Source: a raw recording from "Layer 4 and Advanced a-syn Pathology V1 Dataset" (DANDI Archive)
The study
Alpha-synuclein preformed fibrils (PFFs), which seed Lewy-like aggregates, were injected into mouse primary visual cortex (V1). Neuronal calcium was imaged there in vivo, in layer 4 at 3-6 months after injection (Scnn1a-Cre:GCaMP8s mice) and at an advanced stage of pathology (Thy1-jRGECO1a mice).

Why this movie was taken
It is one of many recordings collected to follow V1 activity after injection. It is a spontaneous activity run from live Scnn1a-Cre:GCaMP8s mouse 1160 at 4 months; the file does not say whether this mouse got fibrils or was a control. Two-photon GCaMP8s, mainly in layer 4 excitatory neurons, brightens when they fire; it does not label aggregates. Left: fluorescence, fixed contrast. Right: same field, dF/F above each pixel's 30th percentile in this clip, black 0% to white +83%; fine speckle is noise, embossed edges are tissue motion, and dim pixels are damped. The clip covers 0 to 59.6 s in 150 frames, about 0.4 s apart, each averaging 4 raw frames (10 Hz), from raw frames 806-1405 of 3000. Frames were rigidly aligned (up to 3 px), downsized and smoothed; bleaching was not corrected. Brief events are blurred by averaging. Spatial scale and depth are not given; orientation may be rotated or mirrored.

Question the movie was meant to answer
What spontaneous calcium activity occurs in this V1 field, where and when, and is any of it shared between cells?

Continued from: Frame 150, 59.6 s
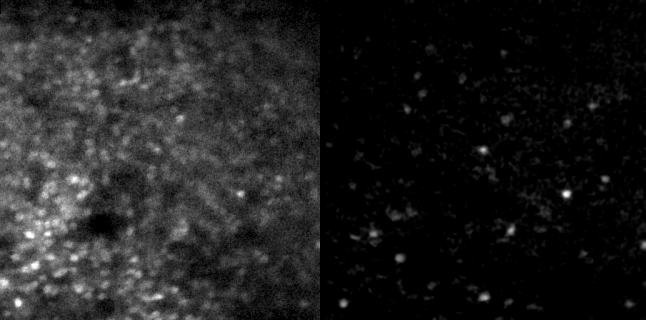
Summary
Layer 4 excitatory neurons of V1 relay thalamic input and amplify it through their own connections. Without a stimulus, ongoing input and arousal still make them spike; calcium enters and GCaMP8s brightens. Here a small, changing set of neurons was active throughout. Scattered cells were raised at 0 s, one fired by 0.4-0.8 s, and several bright-cluster cells rose together at 2.0 s. A soma beside the dark gap, probably a vessel, stayed high from about 9.2 to 18.4 s, and others joined around 13.6-16.4 s. Near 18.8-19.6 s many of these fell as a distant group started, staying active to about 29.2 s. Firing then spread into the bright cluster (30.8-34.4 s) and back to the distant group and an adjacent pair (34.4-42.4 s). At 42.4-44.0 s most active cells fell silent together, the diffuse signal dropped by 20-25%, and a nearly new set followed, led by the cluster at 44.4-48.0 s and quiet there by 50.4 s. Several sites fired around 56 s and mostly wound down by 58.4 s. Motion and field-wide flicker made faint rises uncertain.

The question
Partly answered. Spontaneous activity is sparse, occurs across the field and turns over between neurons; a cell's largest rise typically lasts 2-7 s at half height (median about 4 s, longest about 10 s). Some of it is shared. At 42.4-44.0 s, 18 of 20 raised cells lost more than half their signal, and only 2 of 26 cells active just before were active at 44.8-48.0 s; this many joint losses exceeds what independently shifted traces give. A smaller joint loss occurs near 19.2 s. The silenced cells return to their earlier quiet brightness and inactive cells look much the same, so a focus change is unlikely to be the main cause. Similar joint losses occur in another recording of this mouse and one of a different mouse. Joint onsets, such as those at 14.0 and 56.0 s, do not exceed chance. Nearby cells are not more correlated than chance, so local recurrent excitation is not established. No convincing population-wide burst occurs. Layer 4 identity comes from the labelling, and treatment is unknown, so fibril effects cannot be judged.

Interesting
1. The shared silencing at 42.4-44.0 s comes with a few seconds of unusually still tissue. A change in arousal or movement could withdraw a common drive (moderate confidence that it is neural, low for the cause). In other work, layer 4 excitatory cells respond to running mainly during visual stimulation and little in darkness [PMC5030095]. Pupil, running and lighting records, with a calcium-insensitive reference, would test this.

2. Some neurons stay raised far longer than GCaMP8s decays (half-decay about 0.2 s in fly visual neurons [PMC10060165]), notably the soma beside the gap (9.2-18.4 s). Repeated spiking is likely (moderate confidence); slow calcium clearance in a stressed cell is possible. Cell-attached recording during imaging would separate them.

3. A few neurons are re-recruited. One dim-region soma is strong at 29.2-36.0 s, again at 51.2-55.2 s and at 58.8-59.6 s; the soma beside the gap also returns. These could be unusually excitable or strongly driven cells (good confidence that they recur, low for the cause). Tracking them through all 3000 raw frames and across sessions would test this.

4. A soft patch beside the gap persists at 20.8-29.6 s and partly resolves into two soma-sized spots by 41.6 s. Local neuropil, out-of-focus somata or vessel-linked focus shifts could cause it (low confidence). Imaging several depths with a vessel dye would distinguish these.

